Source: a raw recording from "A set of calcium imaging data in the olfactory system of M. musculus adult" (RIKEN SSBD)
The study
In vivo two-photon GCaMP imaging of sensory neurons, their axon terminals and mitral/tufted (M/T) cells, comparing activity during nasal airflow (natural breathing, artificial sniffing or continuous flow) and during odors at several dilutions.

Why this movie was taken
It is one trial of many, with mixture type and airflow mode varied. Here the label 'BZehx10000' is read as benzaldehyde + ethyl hexanoate, 1:10000 (proportions unknown), and 'Per' as periodic airflow, one artificial sniff per 0.6 s. The structures are inferred to be M/T dendrites in glomeruli; GCaMP variant not recorded. Both panels show the same 509 x 24 µm strip (0.66 µm per pixel, enlarged 3x). Top, gray: smoothed fluorescence. Bottom: dF/F against the 41-46 s mean, blurred 4 µm, detector offset not subtracted; black no change, red +30%, yellow +80%, white +150% or more, blue -25%, cyan -50%. 188 frames, 0.106 s apart (each the mean of 3 scans), cover 41.0-60.8 s of a 315 s recording. No stimulus or breathing trace exists; first odor onset, about 48 s, is inferred from sampled trials of the series. No motion or bleaching correction.

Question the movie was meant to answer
Does fluorescence along the strip change with the airflow cycle or around the presumed odor time, and if so where, when and in which direction?

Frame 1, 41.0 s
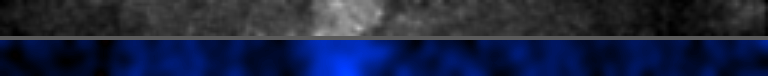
The strip crosses the input layer of the olfactory bulb, where sensory axons carrying the same odorant receptor converge on a glomerulus and release glutamate onto the apical dendrite tufts of mitral and tufted (M/T) cells. Spikes and synaptic input let calcium into those tufts, and GCaMP brightens as it binds it, rising quickly and decaying over several hundred milliseconds. Periglomerular and short-axon interneurons inhibit the tufts, so calcium can also fall. In other work, airflow alone drives many glomeruli, partly because olfactory sensory neurons are mechanosensitive. This trial asks how presumed M/T tufts follow artificial sniffs 0.6 s apart, and what a dilute benzaldehyde–ethyl hexanoate mixture, expected near 48 s, adds to that rhythm.

No odor is expected yet. One patch about 50 µm wide, probably a glomerulus or a slice of one, has the brightest resting fluorescence, consistent with dense GCaMP-filled dendrites, higher resting calcium, or both. Its calcium signal is now roughly a quarter below its own 41–46 s mean, while the flanking neuropil is only slightly below. Those tufts must therefore brighten later in the baseline period, so they are probably caught in a trough between airflow-driven transients. A slower fluctuation or tissue movement could also explain a single low frame.

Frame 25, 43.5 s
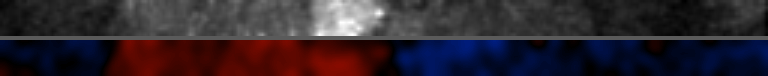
M/T tufts on the two sides of the bright glomerulus are cycling out of step, before any odor is expected. Troughs in the bright tufts at 41.0, 41.6, 42.2, 42.8 and 43.4 s show the rhythm directly: about one cycle per 0.6 s, the presumed sniff period. Each time they fall 15–20% below baseline and rebound to 10–15% above it, so the first low frame was a trough rather than slow drift.

Within each cycle the roughly 130 µm wide active side brightens first (41.8, 43.5 s), while the opposite flank is still slightly below baseline. The flank peaks about 0.2 s later (42.0, 43.1 s), and the bright glomerulus peaks between them. At 42.3 s only the roughly 70 µm beside the bright glomerulus was raised, so the active side probably holds at least two glomeruli with different timing. Sensory input latency and local inhibition probably set these phases, as reported for M/T cells elsewhere. Opposite signs across steady borders argue against uniform movement.

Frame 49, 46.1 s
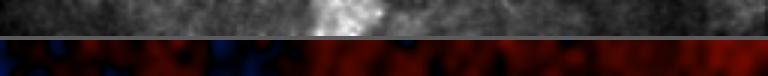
M/T tufts keep cycling with the presumed airflow, each territory holding its own phase, and no extra odor-like response has appeared. Folded on 0.6 s, the moments since 43.5 s form one sequence. The roughly 65 µm beside the bright glomerulus recovers first (45.2 s), while the bright tufts are still at their trough. The outer active zone and the bright glomerulus then rise (43.5, 44.8 s), and the opposite flank is raised last (46.1, 44.4 s) before nearly all of them fall (44.0 s).

At 44.4 s the adjacent zone is already low while the outer zone is near baseline, which strengthens the two-glomeruli reading. The far edge beyond them brightens weakly with the late flank, so it is probably another territory.

Each rise probably reflects sensory glutamate release, and each fall calcium clearance plus periglomerular inhibition. Bright spots within the glomerulus hold position, again arguing against tissue movement. Without an airflow trace, the locking remains inferred.

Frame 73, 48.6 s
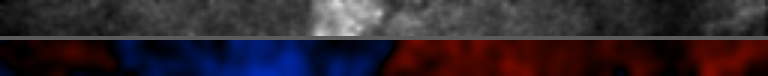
M/T tufts continue their phase-shifted cycle through the expected odor onset, with no sustained odor-like rise by 48.6 s. Folded on 0.6 s, the active side brightens first (46.5 s), joined by the bright glomerulus (47.8 s). The opposite flank follows (47.4 s) and is still raised at 48.6 s, when the active side is low. All then approach their trough (46.9, 48.2 s). The adjacent zone is already low at 47.4 s while the outer zone stays near baseline, and the far edge again goes with the late flank, supporting separate territories.

The bright glomerulus dips to about a quarter below baseline at 48.2 s, no deeper than at 46.4 and 47.6 s, so this is an ordinary trough rather than early odor suppression. It rebounds to about 14% above baseline by 48.4 s and is already declining again at 48.6 s. Calcium clearance between sniffs, perhaps helped by periglomerular inhibition or weaker sensory glutamate release, probably explains each dip. The spots dim in place, arguing against lateral movement.

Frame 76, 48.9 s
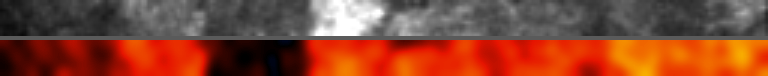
M/T tufts in several territories have now produced the first odor-like response, breaking the earlier rhythm. At 48.7 s the bright glomerulus is in its usual trough, about a fifth below baseline, and the flank only slightly low. A sharply bounded outer zone, about 60 µm wide, rises first at 48.8 s, so far no more than on an ordinary sniff, while part of the distal flank is already above baseline, earlier than usual. By 48.9 s the outer zone stands about 35% above baseline, the bright glomerulus about 40%, the near flank about 35% and the distal flank about 50%; the far edge is also rising. At this phase of the cycle the flank was slightly low at 43.5 s, so this is not simply its usual late rise.

Odor-activated sensory axons probably add synchronous glutamate drive to airflow input; which component acts is unknown. The adjacent zone barely exceeds baseline and misses its usual early peak of 10% or more, so its receptor may be poorly driven, or periglomerular inhibition may hold it down. This selectivity and the staggered onset argue against a focus shift. The next sniffs must confirm the response.

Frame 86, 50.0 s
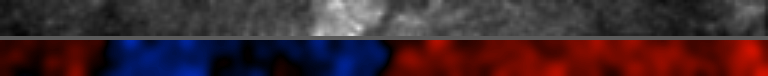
M/T tufts repeat the odor-like response on a second cycle, which supports a real response over a single fluctuation. In the opposite flank, calcium reaches roughly 75–80% above baseline at 49.2 s, with patches near 90%, falls to about 30% by 49.5 s and returns to roughly 65% at 49.7 s. The bright glomerulus responds on both cycles too, about 50% above baseline at 49.0 s and 43% at 49.6 s, three to four times its ordinary peaks. The far edge follows more weakly, about 40% and then 30%. Odor input has probably enlarged airflow-linked rises in all three. At 50.0 s the flank remains about 15% above baseline, probably because calcium has not fully cleared, while the bright glomerulus is already slightly low.

The outer zone gives an enlarged response only once. It rises again at 49.6 s, but by only about 10%, the size of its usual airflow peak. Recruited periglomerular inhibition, or weaker glutamate release as sensory input adapts, could explain this.

The adjacent zone is low through the first response and rises about 20% at 49.5 s, only as much as its largest earlier peaks, so it shows no clear odor excitation.

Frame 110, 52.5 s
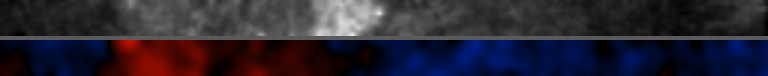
M/T tufts in the opposite flank have lost their odor-like surplus and are returning to the airflow rhythm. That flank is near baseline by 50.4 s, a phase at which it was raised before odor (44.4 s), then only modestly raised at 52.1 s and slightly low at 52.5 s. The enlarged response thus lasted roughly 1.3 s; odor offset, sensory adaptation or recruited inhibition could have ended it.

The bright glomerulus keeps cycling but is shifted down for about two sniffs. After a weak rise to 4% above baseline at 50.1 s, its next two peaks (50.8, 51.5 s) stay about 6% below baseline and its troughs deepen to about 30% below; it is slightly raised again by 52.0–52.1 s. Weaker sensory glutamate release could cause this as well as periglomerular or short-axon inhibition: elsewhere, M/T calcium suppression nearly always came with reduced glutamate (PMC8059884). At 51.3 s the adjacent zone rises across a sharp border, arguing against a focus shift.

After a last normal peak at 50.1 s, the adjacent zone's airflow peaks shrink from 10–20% to about 5%, so it may be left less excitable. By 52.5 s the active side leads again, much as at 43.5 s.

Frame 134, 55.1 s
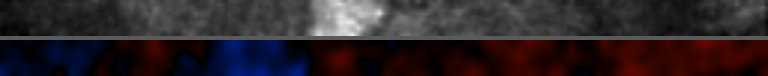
M/T tufts have settled back into the phase-shifted airflow rhythm, with no further odor-like response. Folded on 0.6 s, the adjacent zone recovers first while the bright glomerulus is still deeply low (54.2 s). The active side then leads, and the outer zone and bright glomerulus rise together (53.8 s). The opposite flank becomes modestly raised as the adjacent zone falls (55.1, 53.4 s), before all dim (53.0 s). This matches the pre-odor order, so timing probably again reflects sensory input latency and local inhibition. Odor may have ended, or the tufts adapted to it.

The bright glomerulus rises again to about 6% above baseline at 53.8 s, the phase at which it stayed low at 50.8 s, so its suppression was brief. Its dips of a fifth to a quarter at 53.0 and 54.2 s are again the size of ordinary pre-odor troughs. Slow drift or bleaching would not give these repeated recoveries. The adjacent zone keeps its timing but peaks only about 5% above baseline, well under its pre-odor 10–20%; lasting weakening of its sensory drive or slow drift of the tissue could explain that.

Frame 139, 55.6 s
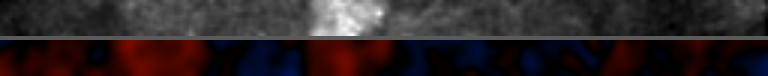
M/T tufts run through almost one whole airflow cycle here, and the order appears directly in consecutive moments, without folding on 0.6 s. The opposite flank is still raised at 55.2 s as the adjacent zone and bright glomerulus fall. All territories are then near or below baseline at 55.3–55.4 s. By 55.5 s the outer and adjacent zones are raised while the flank stays low. The bright glomerulus follows at 55.6 s, when the flank has only returned to about baseline.

The bright tufts fall over about 0.3 s, to about a quarter below baseline, but recover in 0.1–0.2 s. Fast rise and slower decay fit a glutamate-driven calcium transient. This trough is shallower than the 30% lows of 51.2–51.8 s, when the peaks were also missing, which supports a real, brief suppression then.

The adjacent zone slips from about 5% above baseline to just below it within 0.1 s, through earlier loss of sensory drive, local inhibition or both; airflow-locked movement remains possible. The far edge is slightly low at 55.1 s while the flank is raised, so it does not reliably follow the flank, as noted earlier.

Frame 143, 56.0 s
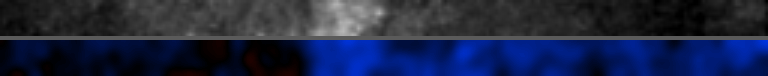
M/T tufts complete another airflow cycle, with troughs about 0.6 s apart again confirming the period. Calcium clears in order: the adjacent zone is slightly low at 55.6 s and clearly so by 55.7 s, the bright glomerulus and outer zone fall below baseline by 55.8–55.9 s, and the opposite flank drops after only a weak rise at 55.7 s. The far edge outlasts them, still raised at 55.8 s, which supports a late territory of its own.

By 56.0 s the adjacent zone is back at baseline, first to recover, while the bright tufts are leaving a trough of a little under a quarter below baseline. The flank is still sinking, to about 12% below baseline, much the same depth as its other recent troughs. These opposite changes, with bright spots holding position, argue against a focus shift as the whole explanation.

The flank's small rise, about 4% above baseline, probably reflects weaker sensory drive on this sniff; bleaching or drift could contribute. The next sniff should help distinguish these.

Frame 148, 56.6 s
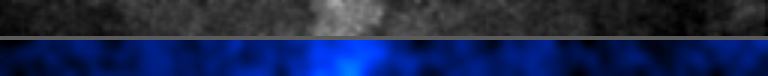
M/T tufts complete another airflow cycle, and the opposite flank's recovery answers the question left at 56.0 s. At 56.1 s the outer zone is up by about 12% and the bright glomerulus by less, while the flank is still low. The flank reaches baseline at 56.2 s and is modestly raised along most of its length at 56.4 s. Its weak previous rise was therefore probably sniff-to-sniff variation in sensory drive or inhibition; bleaching, drift or lasting inhibition would not reverse so quickly.

The adjacent zone gets no further than baseline this time and is low by 56.2 s, while the bright tufts beside it are still raised. Its sensory drive may be weaker than before odor, or local inhibition may cut it short.

The bright tufts again rise within about 0.1 s and decline over 0.4 s, to about a quarter below baseline, as all territories reach a trough at 56.6 s. The far edge barely leaves baseline while the flank is raised, so its airflow drive is weak.

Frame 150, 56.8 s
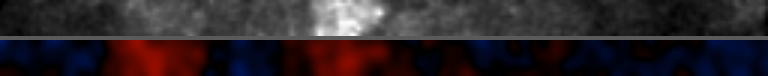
M/T tufts launch the next airflow cycle in the usual order. By 56.7 s the outer zone and much of the adjacent zone are slightly above baseline, while the bright glomerulus and opposite flank are still low. By 56.8 s the outer zone and the bright tufts each reach just over 10% above baseline, but the adjacent zone has slipped back to around baseline. The flank has only just recovered.

The bright tufts brighten by about half within 0.2 s, probably as synchronous sensory glutamate release admits calcium. Their spots brighten in place, and the part that dipped deepest also rises most, so much the same tufts probably carry both phases.

The adjacent zone's early fall suggests brief sensory input or fast local inhibition. Its rise is only about 2% above baseline, again far below its pre-odor 10–20%, so the weak peak near 56.0 s was not just a missed moment; this zone's airflow response stays reduced.

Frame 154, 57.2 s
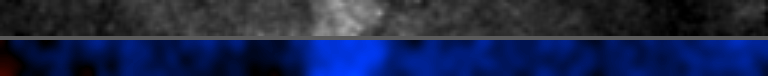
M/T tufts complete the falling half of this airflow cycle, handing activity from the active side to the opposite flank before calcium clears almost everywhere. The flank rises modestly at 56.9 s as the outer zone fades, stays raised at 57.0 s while the outer zone and bright glomerulus return to baseline, and is low by 57.2 s. The bright tufts fall over about 0.3 s to a little over a fifth below baseline, again an ordinary trough about 0.6 s after the last.

The adjacent zone bottoms at 57.0–57.1 s, then is nearing baseline beside the bright glomerulus at 57.2 s, while those tufts are still sinking. Both its fall and its recovery lead, so earlier sensory input may explain its brief rise as well as the fast inhibition I favoured earlier.

Fine oblique processes stand out in the flank at 56.9–57.0 s, probably filling dendrites, though a slight airflow-locked focus change could contribute.

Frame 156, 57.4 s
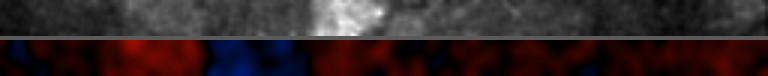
M/T tufts start the next airflow cycle in the familiar order about 0.6 s after the last, with no odor-like addition. From the shared trough, the outer zone is first to rise clearly above its mean, by about 13% at 57.3 s, while the bright glomerulus has climbed only to about baseline and the opposite flank is still low. By 57.4 s the bright tufts and flank are slightly raised. Staggered sensory glutamate release probably drives this sequence; the flank stays far below its odor-period peak.

The adjacent zone reaches only about baseline at 57.3 s, then falls about 5% below it as the outer zone beside it stays high. This sharp border supports two glomeruli with separate receptor input. The fall could follow simply from sensory drive ending: the decay half-time of GCaMP6f is about 65 ms at body temperature in vitro (from PMC5138832), so with a fast variant such a small drop in 0.1 s needs neither strong inhibition nor movement, though a slower variant would leave movement possible.

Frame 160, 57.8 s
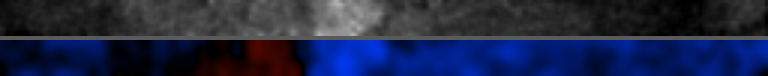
M/T tufts finish another airflow cycle, and the adjacent zone starts the next while its neighbours are still low. The opposite flank takes over at 57.5 s as the outer zone fades. The bright tufts fall over about 0.3 s to about a fifth below baseline, and all territories are low by 57.7 s, about 0.6 s after the last trough.

At 57.8 s the adjacent zone, mainly its half beside the bright glomerulus, has risen about 5% above baseline, while the bright tufts are barely leaving their trough and the flank is still low. Its lead probably reflects earlier sensory glutamate release, though local airflow-locked movement remains possible. The 0.6 s cycle is not a whole number of frames, so its brief peak could have been partly averaged out near 57.2–57.3 s.

The near part of the flank stays slightly raised at 57.6 s after the distal part reaches baseline, so the flank may hold more than one territory.

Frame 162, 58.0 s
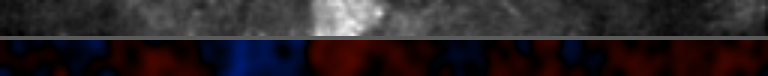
M/T tufts relay the new airflow cycle from the adjacent zone to the outer zone and bright glomerulus, then weakly to the opposite flank. At 57.9 s the outer zone is about 10% above baseline, and the bright tufts climb from their deep trough to slightly above baseline within about 0.1 s, while the flank is still mildly low. By 58.0 s the bright tufts hold a modest rise, the outer zone is fading, and the flank has recovered to about baseline, its distal part slightly higher. Staggered sensory glutamate release probably sets this order; no odor-like surplus appears.

The adjacent zone passes through baseline at 57.9 s and is about 5% below it by 58.0 s, so this fall takes about 0.2 s. That fits calcium clearance and GCaMP unbinding, though movement is not excluded. A fine oblique process stands out in the flank while its surroundings are only near baseline, so a slight focus change may contribute there.

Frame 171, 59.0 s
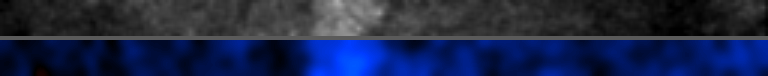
M/T tufts run through more than one airflow cycle, with shared troughs at 58.4 and 59.0 s confirming the 0.6 s period and no odor-like surplus. The bright tufts sink to about a quarter below baseline both times, but by 58.6 s they and the outer zone are modestly raised. The near part of the opposite flank follows, about 10% up at 58.7 s, and stays raised at 58.8 s as the bright tufts slip below baseline. Staggered sensory glutamate release probably still sets this order.

The near flank is raised at 58.8 s up to a sharp border, while the distal part is near baseline. That border also separates brighter from dimmer resting neuropil. This strengthens the idea of two territories, as does the distal part's earlier start to the odor response.

The flank falls from about 10% above to 10% below baseline within about 0.2 s, as nearly all territories dim. A fast GCaMP variant could follow that, but a slower one could not easily, so a common axial movement may contribute; stable spot positions exclude only lateral shifts.

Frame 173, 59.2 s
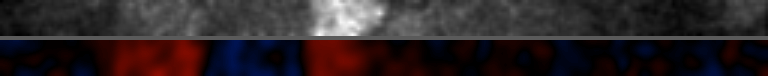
M/T tufts leave the shared trough in the usual order, with the active side first, the bright glomerulus next and the opposite flank last. At 59.1 s the outer zone is about 13% above baseline, and the adjacent zone's half beside the bright glomerulus is slightly raised. The bright tufts have only reached baseline and the flank is still low. By 59.2 s the bright tufts are about 10% raised and the flank is near baseline, without odor-like surplus.

The bright tufts brighten by nearly half within 0.2 s, probably from sensory glutamate drive. The side facing the flank lags, still slightly low at 59.1 s and only half as raised as the rest at 59.2 s, so input may be uneven within this glomerulus, or a neighbouring territory may overlap its edge.

The adjacent zone falls slightly below baseline while tissue on both sides stays raised or rises. One uniform axial movement would not readily explain this, though it could still deepen the shared trough.

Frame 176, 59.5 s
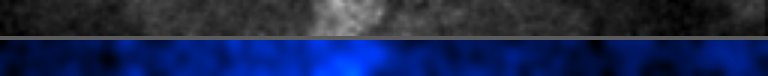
M/T tufts complete the falling half of another ordinary airflow cycle, with no odor-like surplus. The opposite flank is slightly raised at 59.3 s, as the outer zone returns to about baseline and the adjacent zone sinks further; the far edge stays at baseline. The bright glomerulus falls about 10% below baseline at 59.4 s while much of the flank is still near its mean, and nearly all territories are low by 59.5 s. The flank's rise is briefer and weaker than at 58.7–58.8 s, probably from sniff-to-sniff variation in sensory drive.

The bright tufts lose about a third of their fluorescence over 0.3 s, ending a little under a quarter below baseline. GCaMP decay after glutamate input ends could produce this, with axial movement still possible.

Their flank-facing side was late to rise but falls with the rest, before the flank does. This weakens my suggestion of an overlapping neighbour and favors uneven input within one glomerulus.

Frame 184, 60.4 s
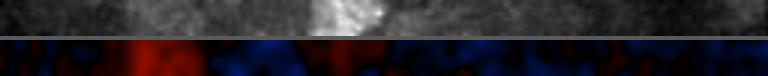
M/T tufts complete one airflow cycle and launch the next, about 0.6 s later, in the usual order. At 59.6 s the active side regains baseline while the bright glomerulus and opposite flank are still low. The outer zone, bright tufts and flank are modestly raised by 59.8 s. The flank stays raised at 60.0 s as the bright tufts slip to about baseline, then to about 14% below it by 60.1 s. The active side leads again at 60.3 s.

The adjacent zone falls by 59.8 s and stays low through 60.1 s, spanning the flank's rise. This opposition supports territory-specific sensory timing over uniform axial movement, though movement could still deepen shared troughs.

The outer zone reaches about 12% above baseline at 60.4 s, close to its 14% at 59.7 s and its usual peak, so it has returned to steady airflow drive after its single odor-like response.

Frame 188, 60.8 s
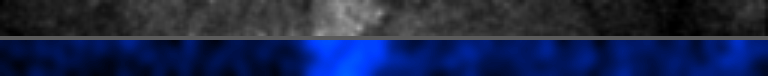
M/T tufts finish the recording with another ordinary airflow cycle, passing activity from the outer zone to the opposite flank before nearly all territories fall. The flank rises modestly at 60.5 s as the outer zone fades. At 60.6 s its near part is still up by almost 10%, while the bright glomerulus has slipped below baseline and the distal part is near its mean, again favoring two flank territories.

The bright tufts fall over about 0.3 s to about a quarter below baseline, about 0.6 s after the last trough. By 60.8 s the adjacent zone is already less low, so it again leads recovery. This staggering fits sensory timing and GCaMP decay better than common movement alone.

Overall, the airflow-period rhythm persists throughout. The clearest odor-like change is the increase at 48.9–50.2 s, over two cycles in the flank, bright glomerulus and far edge and once in the outer zone. The bright glomerulus then runs low for two sniffs, and the adjacent zone's airflow peaks stay smaller. With one trial and no stimulus trace, odor causation is inferred.

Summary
Olfactory sensory axons drive M/T dendrite tufts within glomeruli. Spikes and synaptic input raise calcium, while clearance and probably local inhibition lower it. Presumed tufts cycle every 0.60 s from 41.0 s to the end, with troughs seen directly on each sniff. The adjacent zone leads the bright glomerulus by about 0.1 s and the outer zone by about 0.04 s; the opposite flank lags it by 0.07–0.1 s. The bright tufts swing from roughly 10% above baseline to 20–25% below it; other territories swing about 10–15% each way (detector offset not subtracted, so true changes are larger).

Around the presumed odor, the outer zone and bright glomerulus rise strongly at 48.9 s. The flank reaches 75–80% above baseline at 49.2 s and about 65% at 49.7 s; the bright glomerulus reaches about 50% and 43%, the far edge 43% and 30%. The outer zone responds once, at about 35%. The flank is near baseline by 50.4 s. The bright glomerulus then cycles below baseline for two sniffs, peaking at –6% (50.8, 51.5 s) with troughs near –30%, and recovers by 52.0 s. The adjacent zone's airflow peaks drop from 10–20% to about 5% or less after 50.6 s.

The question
Yes for the airflow cycle, as far as one label allows. All territories rise and fall at the 0.6 s period in a staggered order, weakest at the far edge. In a matching trial of the same mixture under continuous airflow this rhythm is absent, which supports airflow as its source. That control cannot exclude airflow-driven axial movement; lateral shifts are below 0.3 µm.

Around the presumed odor time, the flank, bright glomerulus and far edge increase over two cycles at 48.9–50.0 s, and the outer zone once. The adjacent zone shows no odor excitation and misses its peak on the first sniff. The bright glomerulus is then suppressed for about two sniffs. The double rise recurs at the same time in the continuous-airflow trial and in the reverse-labelled mixture under periodic airflow, which favors a stimulus over a chance fluctuation. Without a stimulus trace, odor causation remains inferred. The two peaks also appear under continuous flow, so they need not come from sniffing and may reflect a pulsed odor.

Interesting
1. Neighboring territories hold different airflow phases across about 0.2 s. Receptor-specific input latency could set this: sensory terminals elsewhere span a similar range in odor-driven onset latency (PMC8059884). Inhibition could also contribute. Confidence is high in the phases, moderate in the cause. Record airflow, vary its period, and image glutamate in the tufts alongside a calcium-insensitive reference to exclude movement.

2. The bright glomerulus loses its airflow peaks above baseline at 50.6–51.8 s, just after its odor response. A similar low appears in the other periodic trial. Lateral inhibition through periglomerular or short-axon cells, or weaker sensory drive, could cause this; elsewhere M/T calcium suppression nearly always came with reduced glutamate (PMC8059884). Confidence is moderate to high in the dip, low in its cause. Image axon terminals as well as tufts, add odor-free airflow trials, and block GABA receptors locally.

3. Territories differ in odor history: the flank, bright glomerulus and far edge respond twice, the outer zone once, and the adjacent zone is not excited but keeps smaller airflow peaks afterwards. That lasting reduction is not clear in the reverse-labelled trial, so drift is possible. Adaptation, inhibition or mixture components could differ between glomeruli. Confidence is moderate in the differences, low in their cause. Present each component alone with recorded valve timing.

